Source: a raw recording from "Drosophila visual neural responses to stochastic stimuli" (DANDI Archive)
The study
The authors image neurons of the motion-detection circuit in the optic lobe of living fruit flies viewing visual stimuli. They alter ion channel expression in single cell types to ask how the timing of excitatory and inhibitory inputs relates to the speed tuning of motion detection. Mi1 is an excitatory medulla input to T4, the direction-selective cell for moving light edges.

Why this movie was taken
It is one of many recordings collected to measure the responses of individual cell types, with and without manipulation; nobody chose it for what it shows. This is a female control fly with no manipulation listed. Mi1 neurons carry GCaMP6f (brighter when calcium rises), imaged by two-photon microscopy at 930 nm. One grey panel shows fluorescence; no structure is labelled. The clip covers 0 to 59.69 s in 195 frames, each averaging 4 raw frames (about 0.31 s), so faster changes are blurred. Times assume 13 Hz; the series header says 3 Hz, taken to be an error. Frames appear already motion-corrected; 152 raw frames were moved back, so jumps and black margins may be artefacts. Smoothing is 1 px and contrast fixed. Horizontal stripes or uniform flicker are probably stray stimulus light. What was shown during the clip is not stored; scale is not recorded, and orientation may be rotated or mirrored.

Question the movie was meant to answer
Does the calcium signal in Mi1 neurons change over time during the visual-stimulus session, and if so where and how?

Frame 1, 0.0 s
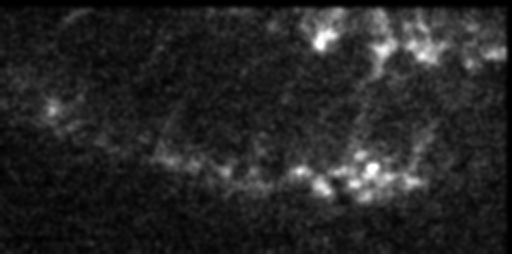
Mi1 neurons repeat column by column through the fly's medulla, each sending one neurite down its column and branching at set depths. In earlier work they are recorded in layers M1, M5 and M9/10 (PMC6845231). L1 is their main input, and driving L1 lowers Mi1 calcium in the deep layers (PMC6079023). Darkness is therefore thought to inhibit Mi1 through L1 glutamate, and brightening to relieve it, so that Mi1 depolarises, calcium enters and its terminals release acetylcholine onto the middle of T4 dendrites (PMC8891015). L1 is not the only brake: losing the glutamate channel GluClα from single cell types spares their responses and GABA channels contribute (PMC6845231), while feedback from C2 lowers Mi1's gain (PMC13211874). This control fly shows how unmanipulated Mi1 calcium behaves, slowed somewhat by GCaMP6f and frame averaging.

The frame fits that columnar plan. Clumps of arbor form one layer, a curved row of small varicosities forms another, and faint neurites slant across the darker neuropil between them, so a terminal need not lie straight below its own arbor. The row is probably the M9/10 terminals and the clumps probably M5, though neither is labelled. Several terminals and arbors already glow well above their neighbours, while the far stretch of the row is mostly dim. A single frame cannot say whether those columns hold more calcium, express more GCaMP6f, or simply lie better in the focal plane, so this is only a starting reference.

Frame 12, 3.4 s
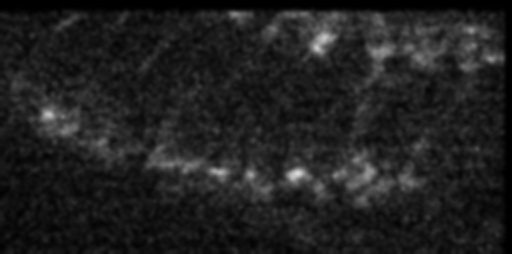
Mi1 calcium falls in one group of neighbouring columns while others hold steady. The most active terminals dip at 0.6 s, recover by 1.2 to 1.5 s, then fade from about 1.8 s and have lost roughly half their signal by 3.4 s. The probable M5 arbors on that side, including the clump joined to this group by a thin neurite, dim by a similar amount, as expected if a voltage change spreads along the whole Mi1 cell. One terminal just beside the group stays bright, and the far stretch of the row holds or brightens slightly, so bleaching or stray stimulus light, which should affect all columns alike, fits poorly.

A local darkening could do this: L1 would release more glutamate and hyperpolarise Mi1, so less calcium enters. In earlier work that inhibition is shared among glutamate and GABA channels in the circuit rather than resting on GluClα in Mi1 alone (PMC6845231). The link is a guess, since the stimulus is unknown. Some thin neurites fade and reappear between frames, as faint calcium-dependent signal or slight focal drift could make them do.

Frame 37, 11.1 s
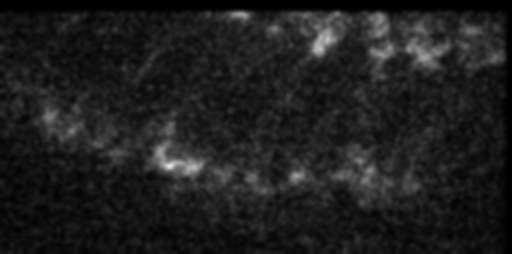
Mi1 calcium now rises and falls in different column groups at different times, which fits cells responding to local light changes. The far and middle columns flare first, climbing from 3.7 s, peaking near 4.6 s and easing by 5.2 s, while the group that faded stays dim. The small inner M5 arbors brighten with them, with neurites slanting down from that side, so they probably belong to these columns. The picture is stored about one column out of place at 4.6 s, but the flare starts before that and the structures stay sharp, so movement is an unlikely cause.

The group that faded earlier is dim at 5.8 s, recovers by 7.4 s and peaks near 8.6 s, so its fade was not bleaching. The outer M5 arbors brighten with it. Both layers dip at about 9.2 to 9.5 s and rebound by about 10.5 s, supporting a signal shared along each Mi1 cell.

By 11.1 s that group is dim again, while a cluster of terminals between it and the far stretch has brightened about threefold within about 1.3 s. Its neighbours have not, so a local brightening that relieves inhibition from L1 is a plausible, unproven cause.

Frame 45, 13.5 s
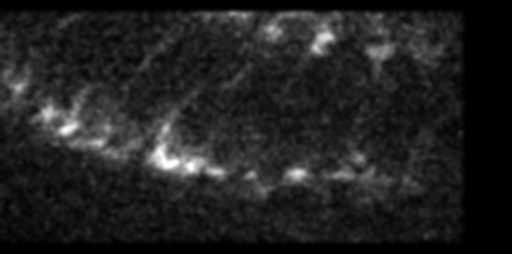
Mi1 calcium climbs in the middle and far columns while the group that pulsed earlier stays low. The middle cluster rises further to a peak near 13.2 s, about one and a half times its level at 11.1 s, and the far terminals, modest at 12.0 s, become distinct bright boutons. A terminal at the very end of the row, faint at 11.1 s, brightens among them. The small inner M5 arbors gain too, and the neurite leaving the middle cluster can be followed well up toward that layer, so these arbors probably belong to the same cells. The lone terminal beside the earlier group also gains, while that group stays low and its larger outer M5 arbor loses about half its signal. Bleaching or uniform stray light would not give these opposite changes.

A gradual release from inhibition in some columns, with renewed inhibition in others, could explain this.

From 12.0 s the picture is stored about one column out of place, which cuts the outermost arbors from view. The opposite trends had begun before that, and sharpness does not change across the step, so tilt or defocus is a weak explanation. Whether the brain moved or only the alignment slipped is not recorded.

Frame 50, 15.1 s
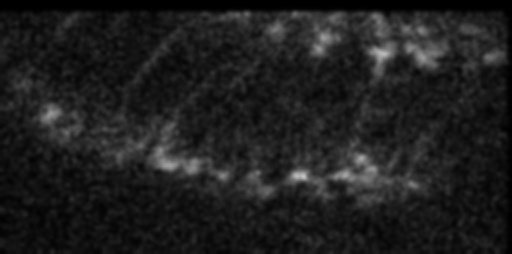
Mi1 calcium falls along the terminal row in sequence, while the group that pulsed earlier recovers partway. The far terminals lose most of their extra signal between 13.5 and 14.2 s. The middle cluster stays fairly bright until 14.5 s and drops sharply by 14.8 s, and the lone terminal gains until 14.5 s before falling back. Meanwhile the earlier group brightens from 13.8 s, as do the probable M5 arbors on its side, and the neurite joining the two becomes traceable by 15.1 s, again fitting a signal shared along each cell. The small inner M5 arbors fade with the middle terminals instead.

Neighbouring Mi1 cells sample neighbouring points in space, so a darkening that reached the far columns first could produce this order by renewing inhibition from L1. That remains a guess.

The picture returns to its usual alignment by 14.8 s, at the same time as the middle cluster's drop, so that one step is less certain. The far decline and the group's recovery both start earlier, while the picture is still displaced, and are more secure.

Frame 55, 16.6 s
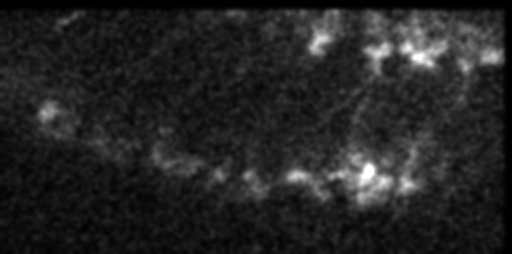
Mi1 calcium rises strongly again in the group that pulsed earlier, while the middle cluster continues to lose it. The group's terminals climb steadily from 15.1 s, reach near their peak by about 16.0 s and stay high to 16.6 s. The probable M5 arbors on that side brighten too, some still gaining at 16.3 to 16.6 s. In the outermost column, a neurite leading from its arbor toward the terminals becomes traceable from 16.0 s. This supports depolarisation shared along each Mi1 cell, with M5 calcium perhaps peaking or clearing later.

The middle terminals fade mainly after 15.7 s, and their neurites fade with them, while the lone and far terminals change little. There is no sideways jump to match these opposite trends, so focus explains them less well than before, though slow tilt remains possible.

The group last peaked near 8.6 s, so the stimulus may be returning to these columns and relieving L1 inhibition, but two pulses cannot establish a rhythm.

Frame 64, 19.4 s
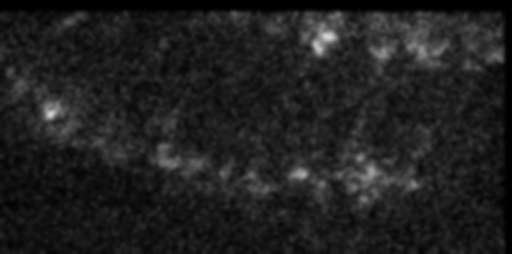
Mi1 calcium completes its second pulse in the group that pulsed earlier, then falls, while one far terminal regains signal. The group's terminals peak at about 17.2 s, drop steeply by 17.8 s, then decline more slowly to a low level by 19.1 to 19.4 s. The probable M5 arbors joined to them peak and fall within about a frame of them, and their connecting neurites fade too. This supports a shared signal along each cell and leaves little room for a long delay between the layers.

The innermost bright M5 clump falls by about a third to 18.2 s and recovers only partly by 19.4 s, so it shares some of this drop but not the continued decline and probably belongs to other columns. The bright far terminal, dim at 17.2 s, about doubles by 18.5 s and then holds or eases slightly, while its neighbours change less; the middle cluster changes little overall.

Renewed inhibition in the pulsing columns would fit, with the slow tail partly reflecting calcium clearance and GCaMP6f decay. At 16.9 s a black alignment margin hides the end of the row, so the far gain should be judged only from 17.2 s.

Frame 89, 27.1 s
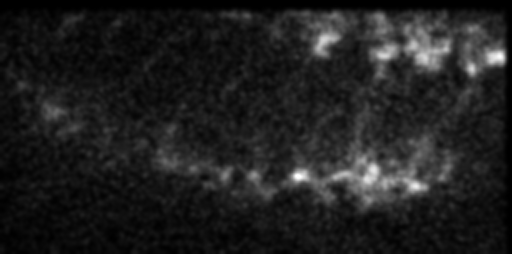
Mi1 calcium rises a third time in the group that pulsed earlier, after passing to the middle and far columns. The group's terminals fade to a low by 23.4 to 24.6 s, while the middle and far terminals brighten in two steps, near 22.2 s and more strongly near 24.0 s. The small inner M5 arbors join the second step, as expected if they belong to those columns. By 25.8 s the balance has reversed. The outermost arbor, dim at 25.2 s, about triples between 25.5 and 25.8 s, and the outermost terminals of the group flare in the same frame, with a neurite traceable most of the way between them. The larger M5 arbor beside it gains mainly from 26.8 to 27.1 s, so columns in this group do not all rise together. The lone terminal stays bright throughout.

Earlier peaks near 8.6 and 17.2 s make a third rise around 26 s a better case for a repeating stimulus, with inhibition alternately lifted and renewed, though its period remains a guess.

From 23.4 s the picture is stored about one column out of place, hiding the outermost arbor, but it is back by 25.2 to 25.5 s, before that arbor flares. The onset is therefore seen, and the displacement does not explain it.

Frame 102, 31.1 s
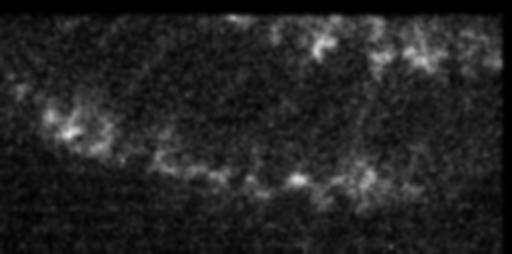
Mi1 calcium ends its third pulse in the group that pulsed earlier, and the far columns then switch on. The group's terminals peak at 27.7 s but stay high until about 29.5 s. The outermost column loses signal first, its neurite fading by 28.3 s and its arbor keeping less than a third of its 27.1 s signal by 30.5 s. The inner terminals and their M5 arbors hold until 29.2 to 29.5 s, then fall together, so columns within the group probably lose their drive at different times. The lone terminal and the middle cluster join a brief rise at 29.5 s, when the lone terminal reaches its brightest so far, and both fall back by 30.5 s.

Between 30.5 and 31.1 s several adjacent far terminals brighten together, some two- to threefold, after only one had stood out. This fits depolarisation as inhibition lifts there after it has returned to the first group, perhaps under a light pattern moving across columns. A slight drift accompanies the far gain and may add to it, but the group's fade began well before.

Peaks near 8.6, 17.2 and 27.7 s are unevenly spaced, which weakens the case for a strictly periodic stimulus.

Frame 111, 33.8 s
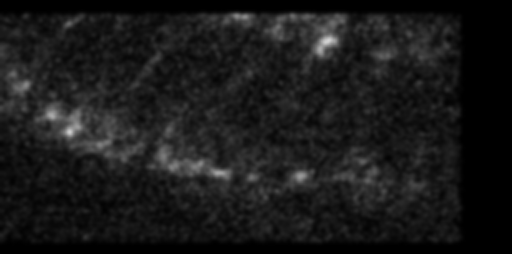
Mi1 calcium finishes falling in the inner columns of the group that pulsed earlier, while the far columns stay active. The larger of the M5 arbors that had stayed bright drops between 31.4 and 32.0 s. Its neighbour fades more gradually, with a neurite traceable toward the terminals at 32.6 to 32.9 s, and is faint by 33.8 s as the terminals below also dim. These columns therefore seem to lose their drive one after another, as a darkening that renews inhibition at different times could produce. The innermost bright M5 clump holds its signal, again suggesting it belongs to other columns.

The far gain lasts: the terminals that switched on at 31.1 s keep most of their signal at 33.8 s, and one at the very end of the row has about doubled by 33.2 s. The middle cluster holds or gains slightly. The lone terminal, usually steady, drops by 32.0 s and stays lower.

The picture is stored about one column out of place in part from 32.9 s and fully at 33.8 s, cutting off the outermost arbor. The opposite trends were already in place before that, so the displacement does not create them.

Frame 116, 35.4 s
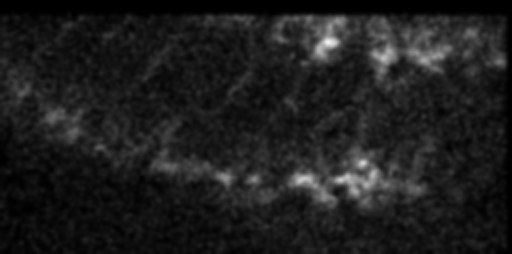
Mi1 calcium starts a fourth rise in the group that pulsed earlier, while the far and middle columns lose theirs. Little changes until 34.8 s. By 35.1 s the far terminals lose about a third to a half of their signal and the middle cluster dims with them. The group's terminals gain slightly at 35.1 s and roughly double by 35.4 s, as do the outer M5 arbors, with a faint neurite between the two layers. Terminals and arbors rising within one frame again fit depolarisation shared along each cell, and this time several columns start together, unlike the third pulse.

A brightening that lifts inhibition here as darkening restores it in the far columns could explain the exchange, though the stimulus is unknown. The lone terminal joins the rise, while the innermost bright M5 clump stays bright throughout.

The picture returns to its usual alignment between 34.8 and 35.1 s, just as the far and middle columns fade, so that step is less secure. The group's main flare comes after the return and is more probably calcium.

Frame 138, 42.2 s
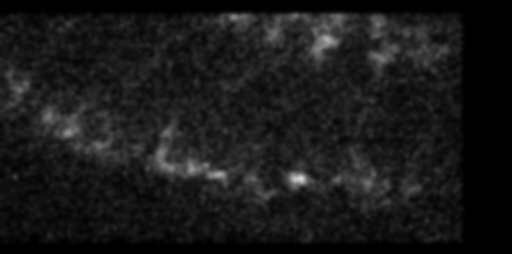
Mi1 calcium completes its fourth pulse in the group that pulsed earlier, then the middle and far columns regain signal. The group's terminals stay high from 35.7 to 38.8 s, brightest near 37.2 to 37.5 s, while a neurite toward the M5 arbors becomes traceable. The terminals fall from 39.1 s, the larger outer M5 arbor holding until about 39.7 s, and both layers fade further by 42.2 s, broadly fitting a signal shared along each cell.

The middle cluster, faint at 36.6 s, about doubles by 40.9 s and stands out at 42.2 s with the neurite above it; far terminals also regain signal by 42.2 s. Light returning there as darkness renews inhibition in the first group could explain the exchange. Peaks roughly 9 to 10 s apart now favour a recurring, if irregular, drive.

The lone terminal and innermost bright M5 clump also dim, lowest near 39.7 to 40.0 s, then partly recover. Those frames are slightly soft, so focus may deepen the low, but the lone terminal had already lost much of its signal by 39.1 s. From 41.8 s the picture is stored about one column out of place, hiding the outermost arbor, well after the group's decline began.

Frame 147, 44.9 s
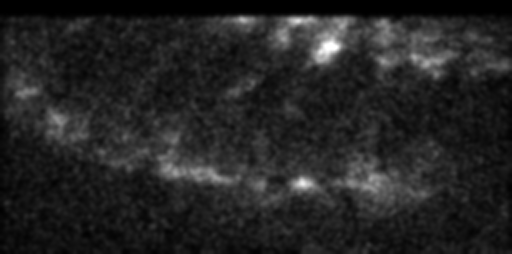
Mi1 calcium rises in the middle columns and in columns beside the pulsing group, and then probably starts a fifth rise in that group. The middle terminals gain about half again by 43.1 s and stay high to 44.6 s, with the far terminals modestly up. The inner M5 arbors climb from 43.1 s: the innermost bright clump is strong by 44.0 to 44.3 s and the small arbors beyond it rise with it. The lone terminal flares from 43.4 to 44.0 s and then eases. The group stays low through 44.6 s, then its terminals and the outer M5 arbors brighten together by 44.9 s, again fitting depolarisation shared along each cell. Onset about 9.5 s after the fourth rise strengthens the case for a recurring drive, though the stimulus remains unknown.

From 43.1 s a neurite becomes traceable from the inner M5 arbors, slanting toward the middle terminals, which supports these arbors serving columns outside the pulsing group.

The picture is stored about one column out of place until 44.6 s, and 44.9 s is the softest frame so far, so the group's first gain needs the next frames to confirm it. The middle and inner M5 rises happen while the alignment is steady.

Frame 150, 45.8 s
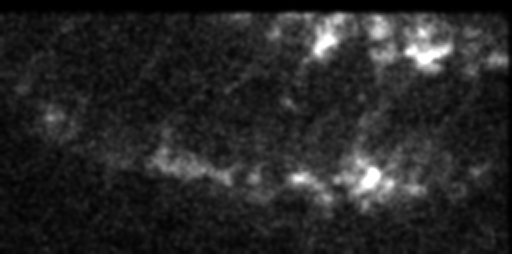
Mi1 calcium does rise a fifth time in the group that pulsed earlier, confirming the onset suspected at 44.9 s. The group's brightest terminal climbs at each step through 45.8 s, and the terminals around it follow. The larger outer M5 arbor gains in parallel, with its strongest step by 45.8 s, when a faint neurite becomes traceable from a neighbouring M5 arbor down to the terminals. This again fits depolarisation shared along each cell, building over about a second, slower than GCaMP6f alone would probably require. A gradual lifting of L1 inhibition, perhaps as light spreads across these columns, could produce it.

The far terminals meanwhile fade, most clearly the outermost one, while the middle cluster dips at 45.2 s and partly recovers. The lone terminal and innermost M5 clump stay bright. The tissue sharpens and drifts slightly after 44.9 s, so focus may add to the first step, but the group's rise continues with little further shift.

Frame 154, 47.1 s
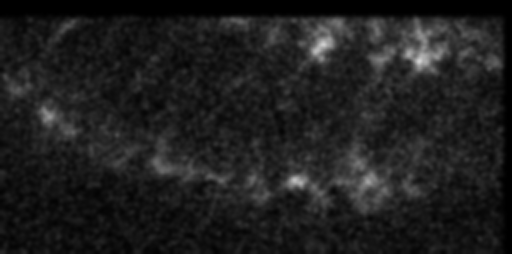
Mi1 calcium ends its fifth pulse in the group that pulsed earlier, and this time columns beside it lose signal too. The group's brightest terminal is already falling at 46.2 s, drops most by 46.5 s, then declines more slowly to 47.1 s. The larger outer M5 arbor dims in parallel and the neurites between the layers become hard to follow, again fitting a signal shared along each cell. With a peak at about 45.8 s, this pulse is briefer than the fourth, so the drive recurs but varies in duration.

The innermost M5 clump and middle cluster also fade by 46.5 s, suggesting that renewed L1 inhibition, perhaps from a broader darkening, reaches more columns at once. The lone terminal dims less, and the far terminals brighten by 47.1 s, which argues against uniform bleaching.

A far neurite emerges from 46.2 s and the tissue shifts by 47.1 s, so tilt may contribute to the far gain and the wider fading; the group's steep fall came before that shift.

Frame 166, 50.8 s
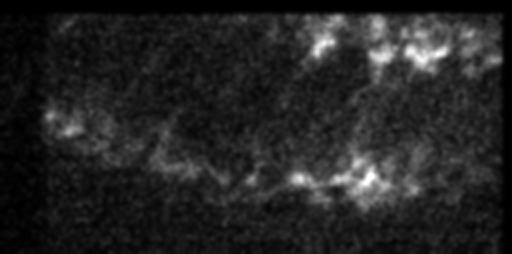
Mi1 calcium rises again in the group that pulsed earlier, only about two seconds after its fifth peak. The group's terminals begin to brighten at 47.4 to 47.7 s, are strong by 48.3 s and stay high to 50.8 s. The outer M5 arbors also gain by 48.3 s, though the larger one dips at 50.2 s and recovers. At 50.8 s the arbor beside it has a neurite traceable most of the way to the terminals, which again fits a signal shared along each cell.

The fall I called the end of the fifth pulse now looks more like a brief interruption, and this quick return weakens the case for a 9 to 10 s recurrence. Irregular local light changes that lift and renew inhibition would fit better, though the stimulus is unknown.

Part of the far row more than doubles by 50.5 to 50.8 s, from a low near 49 s, so these columns can be active at the same time as the group and are not bound to oppose it. The outermost far terminals are partly hidden by a black alignment margin at 48.9 to 49.2 s and again at 50.8 s, so their apparent fading there is not evidence about calcium.

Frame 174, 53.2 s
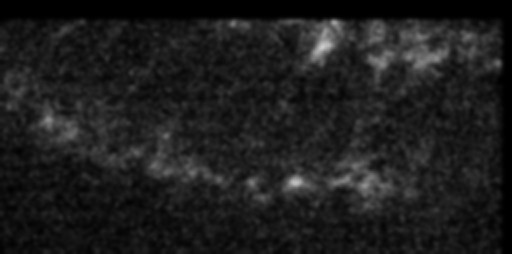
Mi1 calcium stays high in the group that pulsed earlier until 51.7 s, then falls away over about 1.5 s. The larger outer M5 arbor remains bright after the usual alignment returns at 51.1 s and is strongest near 51.7 s, so its late gain was probably calcium rather than an effect of displacement. A neurite can then be followed from it almost to the terminals. Both layers dim from 52.0 s and are weak by 53.2 s, with the neurites nearly lost, again fitting a signal shared along each cell. Renewed inhibition could end the drive, with calcium clearance and GCaMP6f decay prolonging the fall.

The innermost bright M5 clump instead dips between 51.4 and 52.0 s and recovers by 52.6 s, as the group is falling, supporting its place in other columns. The terminals at the far end gain signal at 52.3 to 52.9 s while their neighbour, bright since 51.1 s, begins to fade. Because most columns look dimmer at 53.2 s, slight focal drift may deepen the last step, but the group's decline started earlier.

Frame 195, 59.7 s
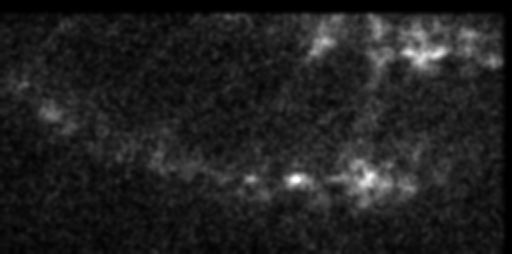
Mi1 calcium reaches a low in the group that pulsed earlier, then rises once more before the clip ends. The group's terminals, the lone terminal and the outer M5 arbors are all dim from 54.2 to 55.4 s. Both layers begin to recover by 56.0 s, and the terminals flare by 56.9 to 57.5 s with a neurite rising from them, again fitting depolarisation shared along each cell. They stay high at 58.5 s and ease by about a fifth by 59.7 s, while the larger M5 arbor holds its level; so small a difference is weak evidence that the layers part.

The middle and far terminals had already dimmed by 56.6 s; the middle cluster recovers in part by 57.8 s and is faint again at the end. Light lifting inhibition in one set of columns as darkness restores it in others could explain this.

No large displacement accompanies the flare and the structures stay sharp, so focus is an unlikely cause. Strong late pulses, as bright as those in the first half, argue against progressive bleaching. Mi1 calcium therefore does change over the session, in local, irregular pulses, though without the stimulus record their cause stays unproven.

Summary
Mi1 cells repeat across the medulla, one per column. In earlier work, L1 activity lowers Mi1 calcium (PMC6079023), so darkness is thought to inhibit Mi1 and brightening to relieve it, with several glutamate and GABA channels sharing the task (PMC6845231). Mi1 then depolarises, calcium enters and its terminals excite T4. Here a row of boutons, probably the M9/10 terminals, lies across the neuropil from arbors that are probably in M5, with slanting neurites between them.

Calcium in one group of columns fell by 3.4 s, then rose repeatedly, peaking near 8.6, 17.2, 27.7, 37.5 and 45.8 s. It dipped at 47.1 s, returned from about 48 to 51.7 s, fell to a low at 54.2 to 55.4 s, and rose again by 57.5 s. The outer M5 arbors followed these terminals closely (correlation about 0.9, no lag longer than a frame), as expected if depolarisation spreads along each cell. The middle terminals peaked near 4.6, 13.2, 24.0 and 43 to 44 s, always when the group was low, and the small inner M5 arbors rose with them (correlation about 0.7). Far columns often joined, and stayed active from 31.1 to 34.8 s. Local light changes could produce this pattern, but the stimulus is unknown.

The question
Yes: Mi1 calcium changes over time, locally and as repeated rises lasting seconds. The clearest evidence is the pulsing group and its outer M5 arbors, which are dim at 33.8 s and several-fold brighter at 45.8 s, while the far terminals do the opposite. Peaks as strong late as early argue against progressive bleaching, and opposite changes argue against uniform stray light. In several stretches (4.3 to 4.6, 12.0 to 14.5, 23.4 to 24.9, 32.9 to 34.8 and 41.8 to 44.6 s) the picture is stored about one column-spacing out of place, always while the group is low. Sharpness does not change there, and the brightness pattern usually shifts first, so the alignment may have slipped by one column as the bright region moved; real brain movement is not excluded. The movie therefore shows where and when calcium changes, but its size only partly. It cannot show whether the stimulus caused the changes, nor test a manipulation.

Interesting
1. Column groups can change in opposite directions (13.5, 33.8, 45.8 s). They may view different parts of the stimulus, or active columns may suppress others through lateral inhibition. The opposition is episodic: the overall correlation between group and middle is only about -0.3, it vanishes outside the displaced stretches, and group and far columns can be active together (50.8 s). In three other control recordings most columns rose and fell together. Map each column's receptive field with sparse noise, then compare small and large spots with inhibitory receptors knocked down in Mi1.

2. Columns within the pulsing group do not always start together: at 25.8 s the outermost arbor and its terminals flared about a second before the larger M5 arbor beside them. A bright edge crossing neighbouring columns would do this, but so would different response thresholds. The order is fairly secure; the cause is unknown. Move a bar at known speeds and test whether the delay scales with speed.

3. The innermost bright M5 clump often stays bright when the pulsing group is dim (33.8 s), and the lone terminal sometimes does (24.0 and 43.7 s). These cells may have higher resting calcium, different drive or simply more GCaMP6f. Their persistence is moderately certain; the reason is unknown. Add a calcium-insensitive red marker and compare darkness, steady light and full-field flashes.

